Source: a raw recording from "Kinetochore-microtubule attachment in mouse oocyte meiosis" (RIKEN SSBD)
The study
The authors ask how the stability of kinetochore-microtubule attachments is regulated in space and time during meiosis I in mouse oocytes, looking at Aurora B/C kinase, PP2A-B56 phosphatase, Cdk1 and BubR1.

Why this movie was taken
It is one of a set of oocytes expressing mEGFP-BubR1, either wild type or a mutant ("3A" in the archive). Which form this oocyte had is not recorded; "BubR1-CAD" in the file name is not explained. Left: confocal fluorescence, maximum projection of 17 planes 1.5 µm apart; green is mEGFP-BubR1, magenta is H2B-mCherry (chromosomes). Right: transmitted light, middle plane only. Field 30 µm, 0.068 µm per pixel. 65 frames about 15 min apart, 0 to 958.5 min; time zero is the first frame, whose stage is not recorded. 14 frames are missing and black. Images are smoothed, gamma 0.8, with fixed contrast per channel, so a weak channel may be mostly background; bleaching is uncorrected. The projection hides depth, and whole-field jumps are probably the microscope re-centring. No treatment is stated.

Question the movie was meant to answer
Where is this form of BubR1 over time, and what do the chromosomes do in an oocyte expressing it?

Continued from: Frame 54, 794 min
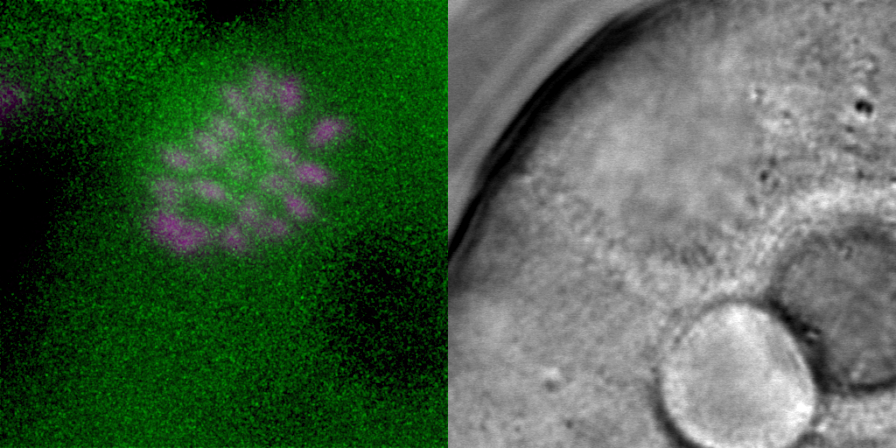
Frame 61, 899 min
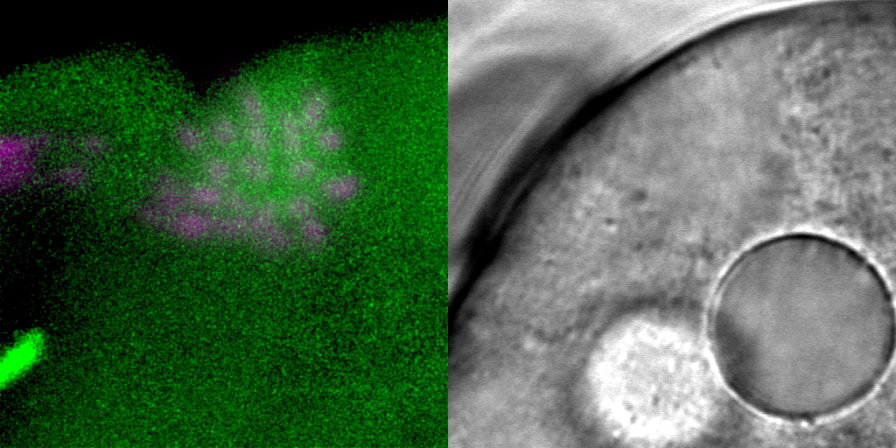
The oocyte is still holding its meiosis II chromosomes in one group, now beyond 14 h of imaging, which fits continued arrest. Between 794 and 899 min H2B marks roughly 20 bodies over about 13 to 14.5 µm, with no split into two sets. Their lower edge becomes a denser row while others remain scattered toward the cortex, so no tight plate is evident; the droplets' changing focus suggests that rolling or depth explains much of this.

Diffuse mEGFP-BubR1 is again stronger among the chromosomes and reaches toward a rounded cortex by 884 min, probably marking spindle near the membrane. Kinetochore foci remain undetectable.

Next to the oocyte, a cleft now separates a lobe with its own BubR1-containing cytoplasm and compact chromatin, firmly favouring a first polar body. Fainter chromatin bodies trail beside its main mass, perhaps loosely gathered chromosomes. A very bright rod near the oocyte margin lacks H2B, so it is probably debris or an aggregate, not kinetochore BubR1.

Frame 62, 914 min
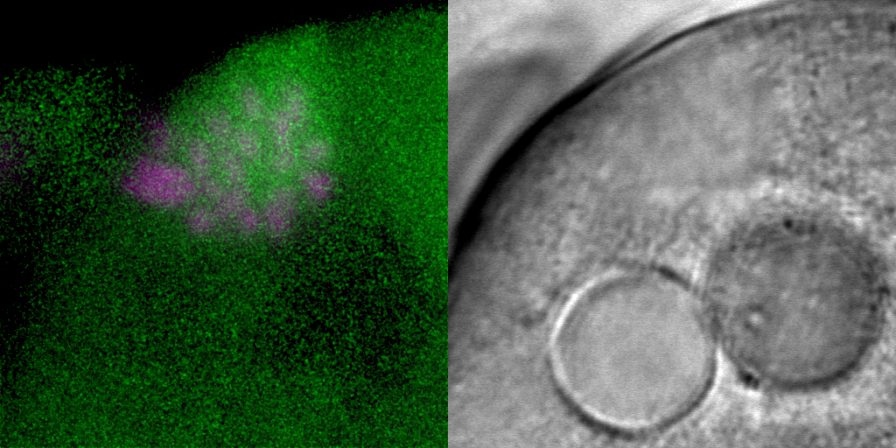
The oocyte is still holding its meiosis II chromosomes in one group beneath the cortex, about 14 by 11 µm with no division into two sets, so continued arrest remains the best reading. The denser row at 899 min has lost its straight edge, and H2B-mCherry now marks a bright clump about 4 µm wide at the group's margin, just below the cleft with the polar body. Several dyads probably overlap there because the oocyte has rolled: the two droplets exchange sharp and blurred outlines in this one step, and the polar body's main chromatin mass has mostly left view. True clustering, or polar body chromatin projected over the edge, cannot be excluded.

Diffuse mEGFP-BubR1 is stronger between the chromosomes and the rounded cortex, filling a dome that ends abruptly beside ordinary cytoplasm, roughly where organelles are sparse. This again suggests a cortical spindle, brought into better view. No kinetochore foci are discernible, so renewed BubR1 recruitment is not evident.

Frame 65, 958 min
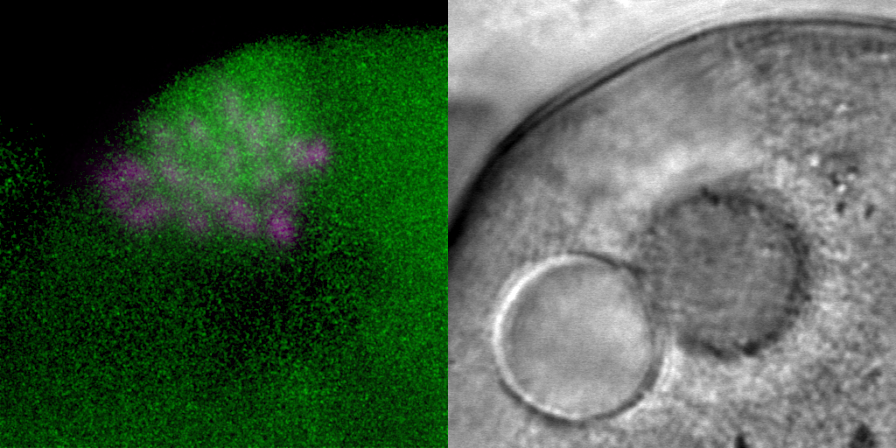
The oocyte ends the recording still holding its meiosis II chromosomes in one group beneath the cortex, consistent with continued arrest. The bright clump at 914 min has loosened by 944 min into separate bodies that stay with the group, so overlapping dyads now explain it better than true clustering or polar body chromatin. At 958 min the brighter chromosomes curve along the deep margin of the mEGFP-BubR1 dome while dimmer ones overlie its interior. The array spans about 15 µm without dividing into two sets. A tilted plate or persistent incomplete congression would both fit; the droplets keep shifting focus, so rolling probably contributes.

Diffuse BubR1 still fills the organelle-poor cortical dome, probably spindle, and no kinetochore foci are discernible. Across the movie, this form reached presumed kinetochores in prometaphase I, faded as bivalents aligned, and did not prevent chromosome separation. Whether it is wild type or 3A, and whether it recruits PP2A-B56, cannot be inferred from this oocyte alone.

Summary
The oocyte began in prophase I, its nuclear envelope keeping mEGFP-BubR1 largely away from the chromatin. The germinal vesicle broke down between 15 and 30 min, probably driven by Cdk1. Bivalents condensed and by 75 min ringed a probable microtubule mass, with BubR1 foci at presumed kinetochores facing inward. From about 165 min bivalents moved inside, and by 240-300 min many lay and stretched along one axis, as expected when opposing microtubules biorient them. Foci dimmed unevenly as attachments probably matured, leaving a few at 359-374 min. A thick band, never a tight plate, gave way between 374 and 389 min to nearly 40 bodies spread over about 22 µm along the former spindle axis, fitting homologue separation, and the last foci vanished in that step. At 404 min a ring of chromosomes and a faint second group lay about 17 µm apart. The nearer set clumped by 434 min, and the oocyte entered meiosis II without visible nuclear reformation. Foci briefly returned at 479 min, when probable polar body chromatin also appeared. About 20 bodies then regrouped beneath the cortex and stayed undivided to 958 min, consistent with metaphase II arrest. Tubulin, tension and Cdk1 activity were not measured.

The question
The movie answers this partly. This BubR1 was mostly cytoplasmic at 0 min, occupied presumed kinetochores from 45 min, and was clearest on the ring's inner edge around 75-195 min. It faded unevenly from about 210-240 min, was sparse by 359 min and gone by 389 min, while a diffuse pool persisted in the probable spindle. Foci reappeared at 479 min but were not discernible later, when dim signal could hide them. Chromosomes congressed slowly, separated by 389 min, and regrouped in meiosis II (749-958 min). Segregation accuracy is unresolved, because sets left view or overlapped. Three companion oocytes of the set also entered anaphase I. One still had bright foci on its bivalents at 300 min, when most had dimmed here, but no oocyte's form is recorded, so the movies cannot show what this BubR1 causes.

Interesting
1. Anaphase began about 6 h after germinal vesicle breakdown, from a thick band with a few BubR1 foci at 374 min. The timing is not unusual for this set: separation was first seen at 329, 359 and 449 min in the companions, two of which still had a bivalent far from the others in the last intact frame. The checkpoint may tolerate a few misaligned bivalents or immature attachments, as reported elsewhere (PMC3898714), though one bivalent can inhibit cyclin B1 loss efficiently (PMC3220673). Timing is fairly secure, cause is not. Test with Mad2 and securin reporters, cold-stable microtubules and matched wild-type and 3A oocytes.

2. The smallest bivalent's lobes stretched to about 2 µm apart at 285 min, drew in to 1.4-1.6 µm at 315-329 min, and sat about 2 µm apart again at 359-374 min, still paired just before general separation. A short bivalent may have a weak, elastic terminal chiasma. Confidence in stretching is moderate, in early separation very low. Test with faster three-dimensional tracking, Rec8 labelling and chromosome spreads.

3. Diffuse BubR1 marked the probable spindle in both divisions, persisting as foci faded. It could be a microtubule-associated pool, or soluble protein filling organelle-poor space. Confidence in enrichment is moderate, in binding low. Test with tubulin co-imaging, an inert GFP control, FRAP and nocodazole.

